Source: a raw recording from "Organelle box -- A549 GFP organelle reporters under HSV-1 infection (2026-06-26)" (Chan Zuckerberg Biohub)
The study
Live A549 human lung adenocarcinoma cells, each well carrying one GFP-tagged organelle marker, are left uninfected or given mCherry-tagged herpes simplex virus 1 (HSV-1) at MOI 3 and filmed on a spinning-disk confocal. For this marker there are 32 infected fields (wells B5, C5) and 9 uninfected fields (well A5).

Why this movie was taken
It is one infected field, well B5, from a systematic collection comparing organelle markers with and without virus; it was not chosen for what it shows. Top left: GFP-tagged G3BP1 (stress-granule marker), a maximum projection that may not span the cells' whole depth. Top right: label-free phase, reconstructed from brightfield, one plane. Bottom left: viral mCherry, which reports infected cells, one plane. Bottom right: Hoechst (DNA), one plane. Seven frames, at 0, 3, 6, 9, 12, 15 and 18 h after virus was added; 0.352 µm per pixel. Cells can move, divide or detach unseen between frames. Contrast is fixed, fluorescence is shown with gamma 0.7 and reduced in size, and the brightest parts can saturate. Bleaching, drift and focus are uncorrected. Fields of one well may overlap and are not independent replicates.

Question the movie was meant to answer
Do the G3BP1 signal, the viral mCherry signal, the nuclei and cell shape change over 18 h after virus is added, and if so when and in which cells?

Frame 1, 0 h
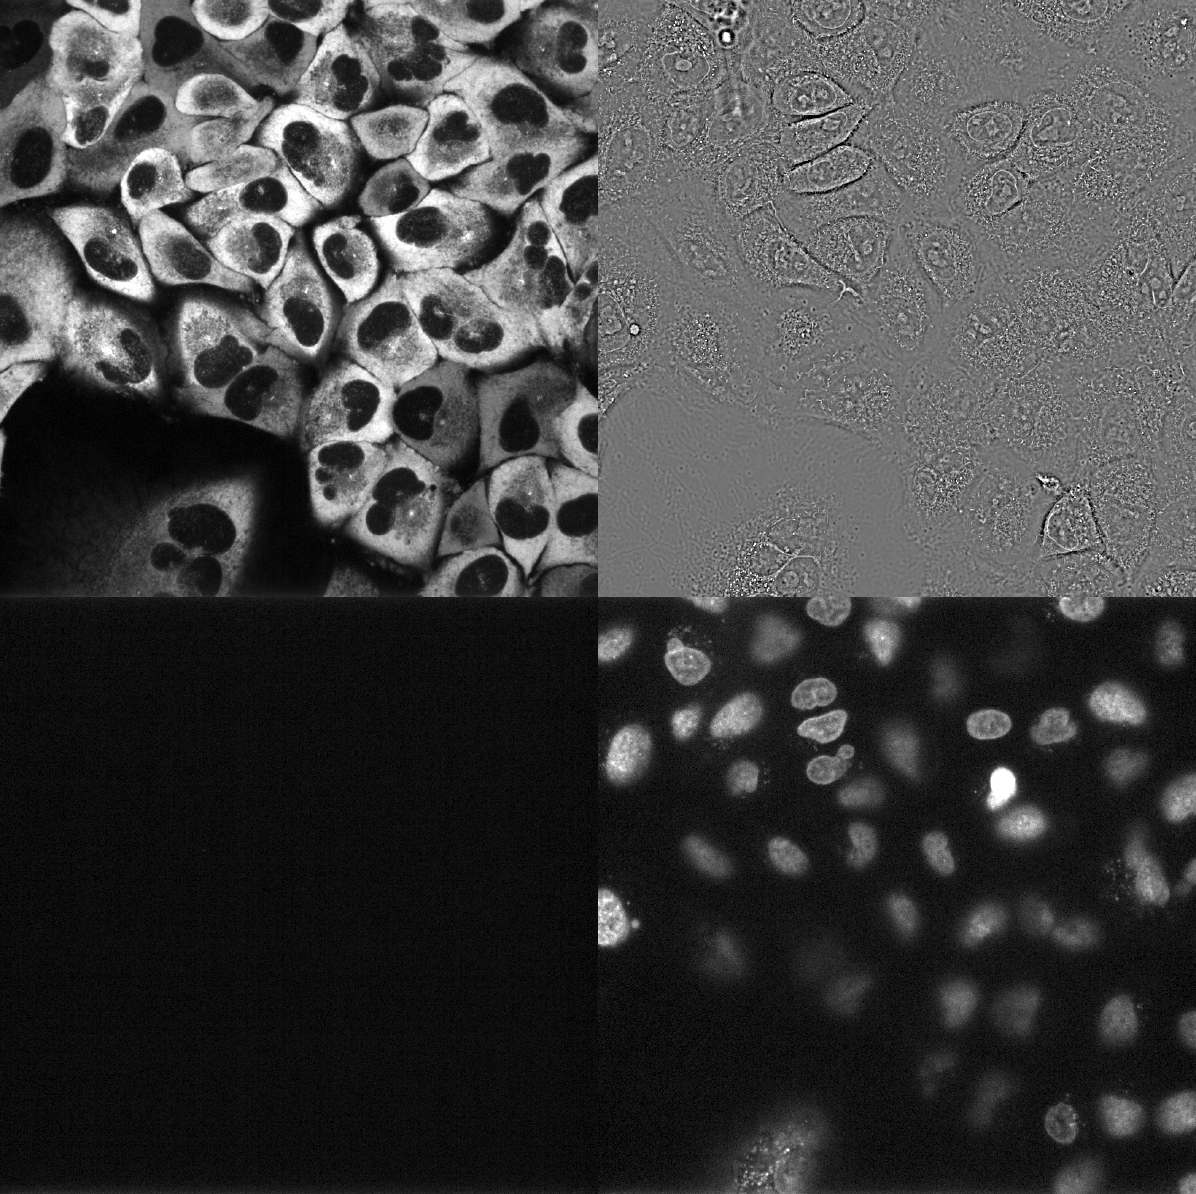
These A549 lung epithelial cells are in an unstressed, pre-expression state, with G3BP1 dispersed through the cytoplasm. G3BP1 is an RNA-binding protein. In other work, when stress kinases such as PKR phosphorylate eIF2α and translation initiation stalls, G3BP1 condenses with the released mRNA into stress granules. HSV-1 delivers its DNA to the nucleus and replicates there. Its double-stranded RNA can activate PKR, but viral ICP34.5, Us11 and the RNA-degrading vhs protein usually restrain that response (PMC4810271), so the film asks whether granules form at all. At MOI 3, about 95% of cells should receive virus if infectious particles distribute randomly.

Here G3BP1 fills the cytoplasm and is excluded from nuclei. Only a few small specks lie near some nuclei, too sparse to indicate a widespread stress response. Brightness differs between neighbours, probably through unequal transgene expression. No mCherry is detectable, as expected before viral genes are expressed, though this cannot show which cells have bound virus. The cells are mostly spread and in contact, bordering a gap that holds one very large cell with several nuclear lobes or nuclei. Lobed nuclei and small satellite nuclei are therefore already present before infection can act. One small cell has an intensely Hoechst-stained nucleus, but phase shows it attached with a clear nuclear outline and nucleoli, so it is in interphase and shows no sign of death; it may simply take up more dye or hold more DNA in this plane.

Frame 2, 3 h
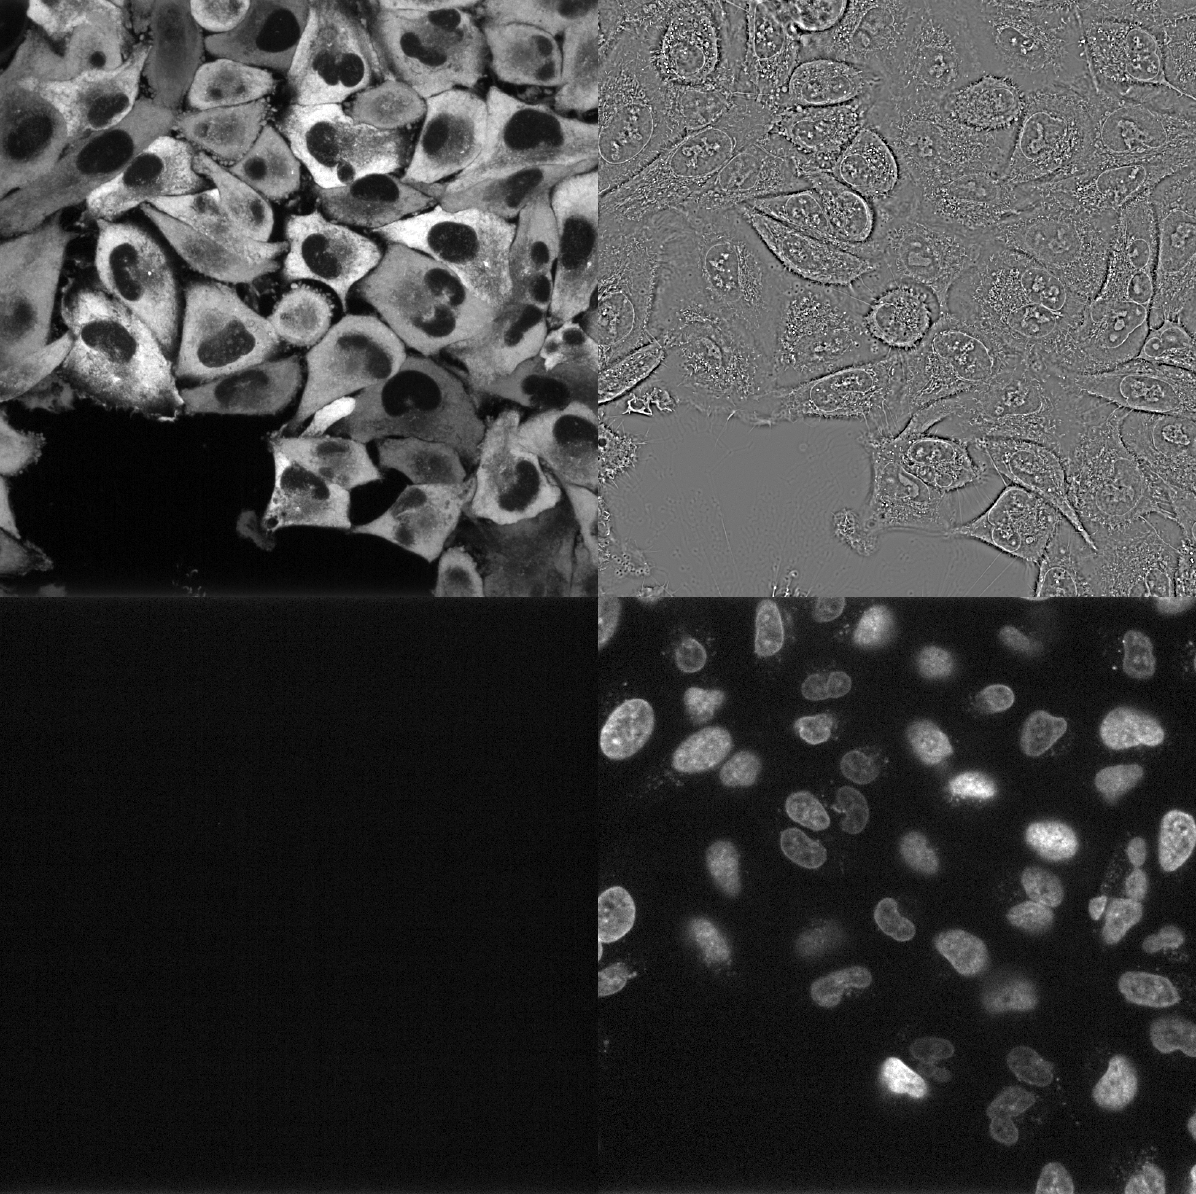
The cells stay free of obvious stress granules while their adhesions and outlines reorganise. G3BP1 is still diffuse in the cytoplasm, with only isolated specks, so there is no sign of widespread translational arrest. Viral mCherry is still undetectable. Entry and immediate-early transcription could be under way by 3 h in other HSV-1 infections, but this reporter does not show them here.

Many cells have become angular or spindle-shaped with spiky margins, and dark spaces have opened between neighbours, suggesting actomyosin contraction and local loss of contact. One cell has rounded up with surface projections, yet its bean-shaped nucleus is not condensed, which argues against mitosis. The giant cell has left the gap, leaving faint strands that are probably adhesion remnants; it may have migrated, retracted or detached. Uninfected fields of the same experiment stay flat at 3 h, which favours an early effect of virus or inoculum over timing or imaging alone, although those fields are sparser and come from another well.

The small cell with the brightly stained nucleus remains attached, and that nucleus is now oval and intact.

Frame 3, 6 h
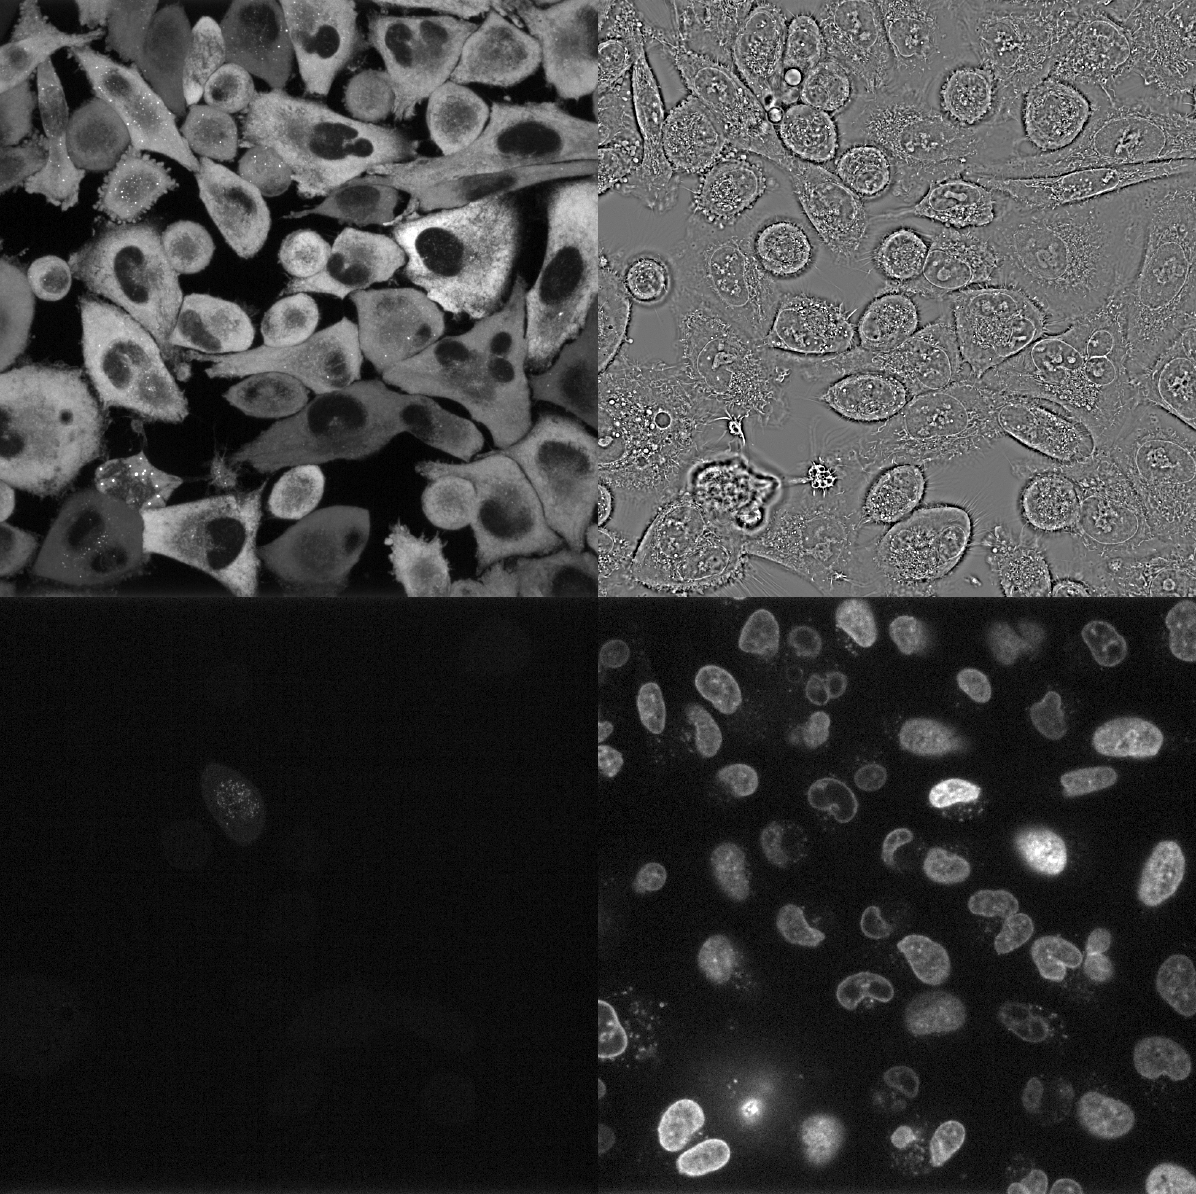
Infection has now become visible, and cell responses are diverging. One spindle-shaped cell expresses mCherry faintly throughout, with bright puncta over its nucleus. These may be viral assembly foci if the tag sits on a capsid protein, but tagged VP26 can also aggregate in nuclei without capsids (PMC3432071). About ten other cells, including a bilobed spindle-shaped cell and a very large cell, carry mCherry barely above background and without clear puncta. The first cell's Hoechst signal forms a rim around a dim interior. In other HSV-1 infections, growing replication compartments push chromatin outward in this way (PMC6832731). Several other nuclei are hollow or crescent-shaped with at most very faint mCherry, so infection is probably wider than the reporter shows, although nuclear shape varied from the start.

G3BP1 now forms small scattered puncta in a minority of cells, perhaps stress granules induced by PKR, or the smaller RNase L-dependent bodies that also contain G3BP1 (PMC13426940). The clearest mCherry-positive cell remains mostly diffuse. The largest puncta lie in a shrunken, refractile cell near condensed DNA, so they may reflect death.

Many more cells have rounded and separated, probably through cytoskeletal and adhesion loss, while others now occupy the former gap, presumably by migration.

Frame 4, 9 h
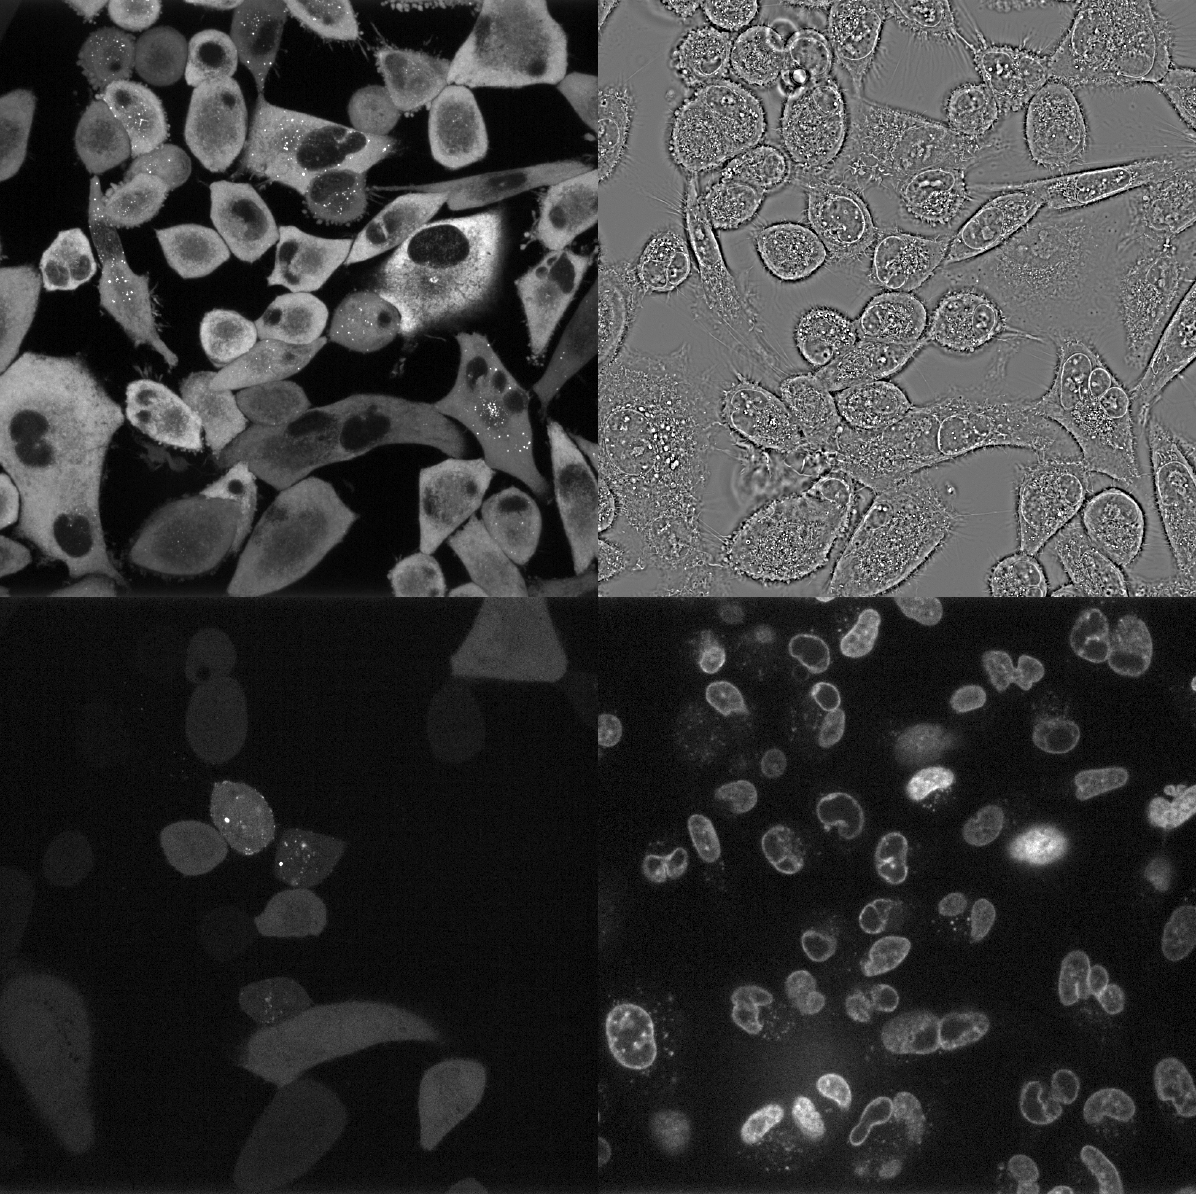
Infection has moved into broad viral gene expression: about twenty cells now make mCherry, roughly a dozen of them clearly. Uneven onset is expected, since the start of HSV-1 gene expression can vary by more than 3 h between cells (PMC5671993). The first positive cell has shortened, and its fine nuclear puncta have given way to fewer, brighter ones, with chromatin still pushed to a rim. Two neighbours also have puncta, while other positive cells are diffuse, which could mean an earlier stage or a different course of infection.

G3BP1 condensation has increased, but mainly in cells without detectable mCherry. A triangular cell with one large and two small nuclei and a large cell with a lobed nucleus, both largely diffuse at 6 h, now each hold about thirty strong granules; the small cell with the bright nucleus has gained about a dozen. The brightest mCherry cells remain diffuse. Viral countermeasures may block granules in productive cells, or translational arrest may delay reporter synthesis in granule-bearing ones. In other work HSV-1 strains F and KOS do not accumulate stress granules (PMC4810271), so granules in only a minority of cells are consistent with usually effective suppression.

Rounding and retraction have opened wider gaps, involving mCherry-negative cells too. At the field edge, two touching cells are joined by a short Hoechst-stained thread between a lobulated nucleus and a fragmented one, probably the product of a faulty division. The shrunken refractile cell has disintegrated or detached.

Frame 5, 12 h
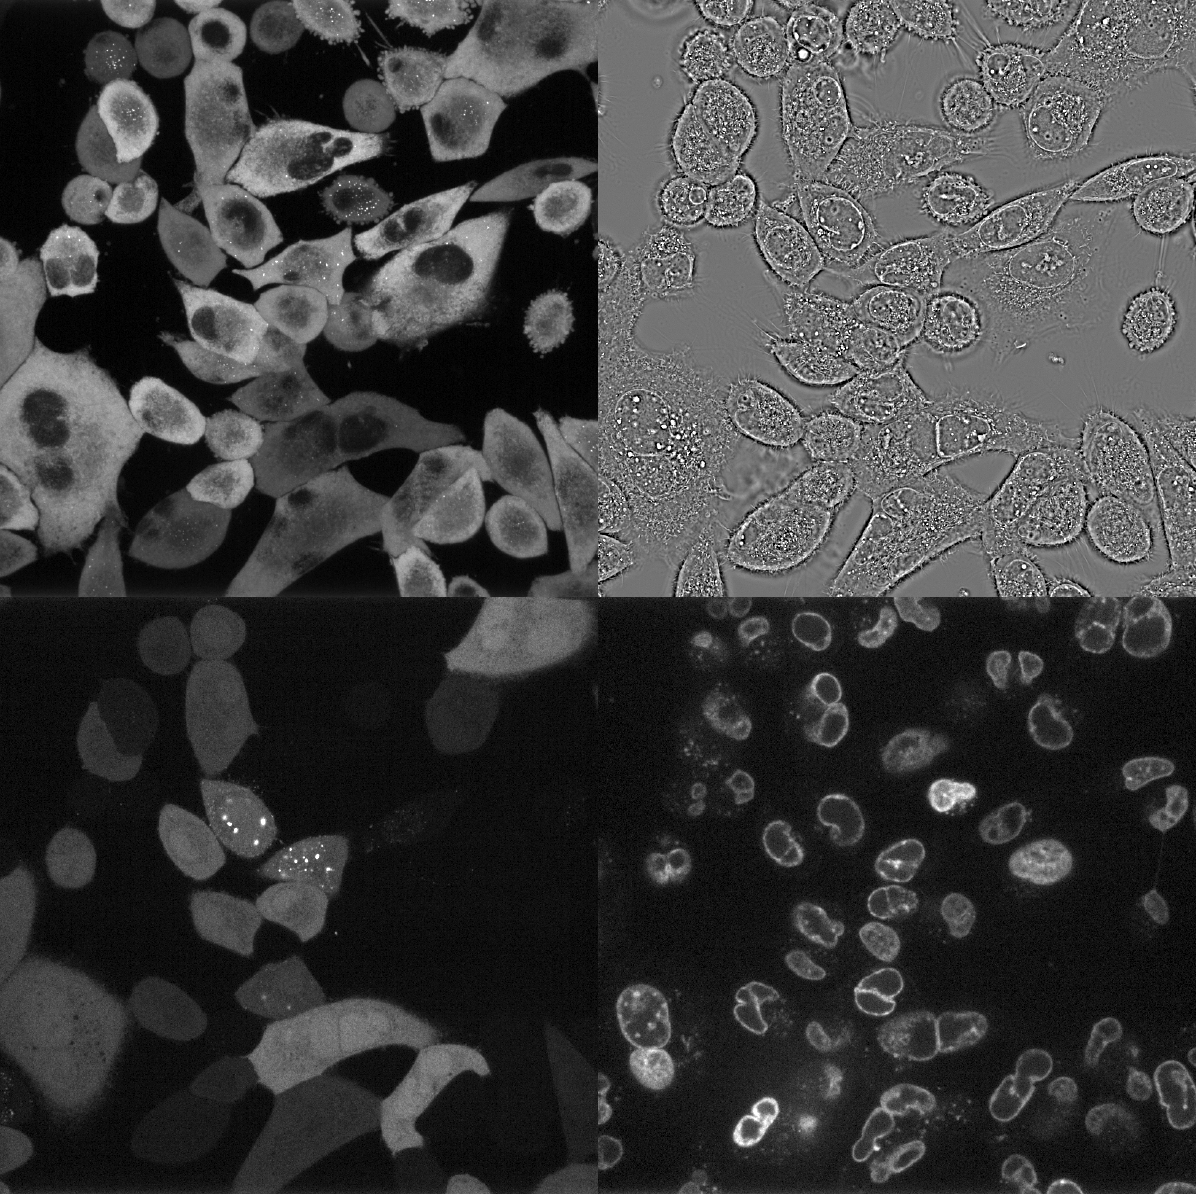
Viral gene expression is spreading and strengthening: about thirty cells now contain mCherry, some only faintly, and the bilobed spindle cell and the very large cell beside the former gap have brightened. The two cells with the clearest mCherry puncta have enlarged or multiplied them, consistent with continuing virus assembly, or with protein aggregation, if a capsid protein is tagged. About half of nuclei show Hoechst rims around dim interiors, probably from growing replication compartments.

Stress granules have not spread. The small mCherry-negative cell keeps them, but the large cell with the lobed nucleus has lost most of its strong ones. The triangular cell is probably the one that has moved a short way into the group beside it, judging by its large lobed nucleus and small satellite nuclei, and its granules have gone; its mCherry is barely above background. Granules therefore seem to dissolve in cells that do not yet express much reporter. One punctate mCherry cell, diffuse at 9 h, now contains small G3BP1 puncta, so granules and reporter can coexist.

Shape changes are not one-way: some mCherry-positive cells have flattened or extended again. The two cells joined by DNA at 9 h have rounded and pulled apart, stretching the connection into a long thin thread that still stains with Hoechst. That suggests an intercellular bridge holding trapped chromatin rather than a simple retraction fibre.

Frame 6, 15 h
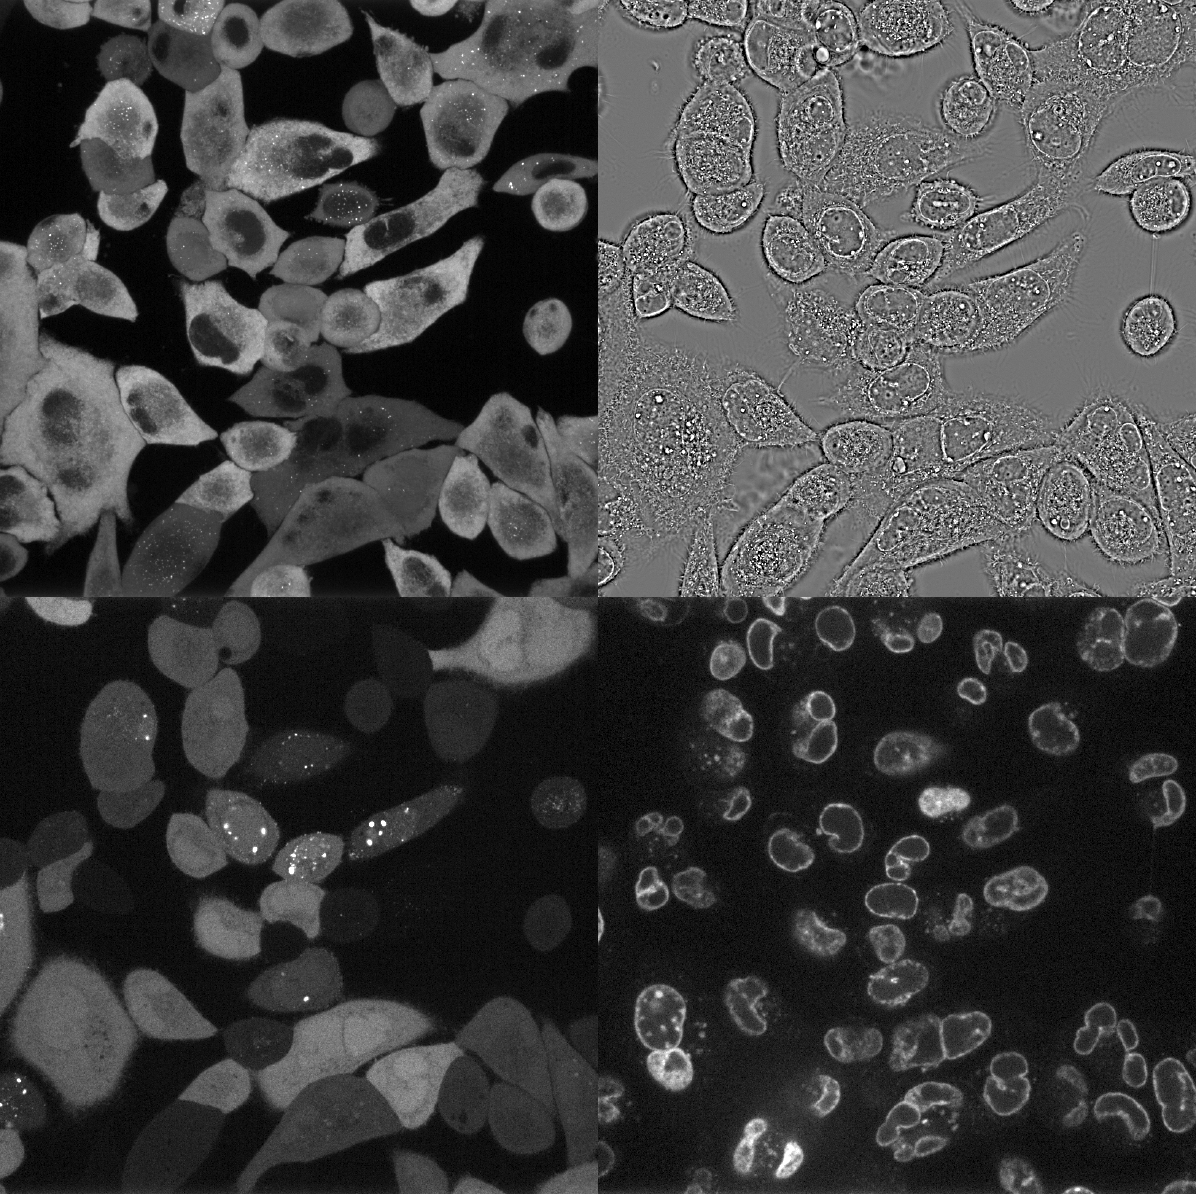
Viral expression has spread to nearly all cells, more than forty now, and mCherry puncta have appeared in more of them. The spindle-shaped cell with only faint mCherry specks at 12 h now has several large puncta, so these structures grew within 3 h; they may be nuclear assembly sites or aggregates. The bilobed and very large cells remain bright but diffuse, so a diffuse signal is not simply an earlier stage.

Two cells that made granules before mCherry now express it. The large cell with the lobed nucleus shows fine mCherry puncta and keeps some G3BP1 puncta. The probable triangular cell, granule-free since 12 h, shows diffuse mCherry about five times brighter than at 12 h. Granules thus preceded detectable viral expression in both, favouring an infection response over unrelated stress. Small G3BP1 puncta now also dot mCherry-positive cells, including a faint oval one and the bilobed cell, while the small mCherry-negative cell keeps its granules. Viral suppression of granules is therefore probably incomplete.

G3BP1 is losing its exclusion from nuclei. In the very large cell, which is still spread, nuclear signal has risen to about half the cytoplasmic level from a fifth at 9 h, and one rounded cell with mCherry puncta has become even across nucleus and cytoplasm and dimmer. Several rounded cells have spread or elongated again, so infection has not caused uniform detachment.

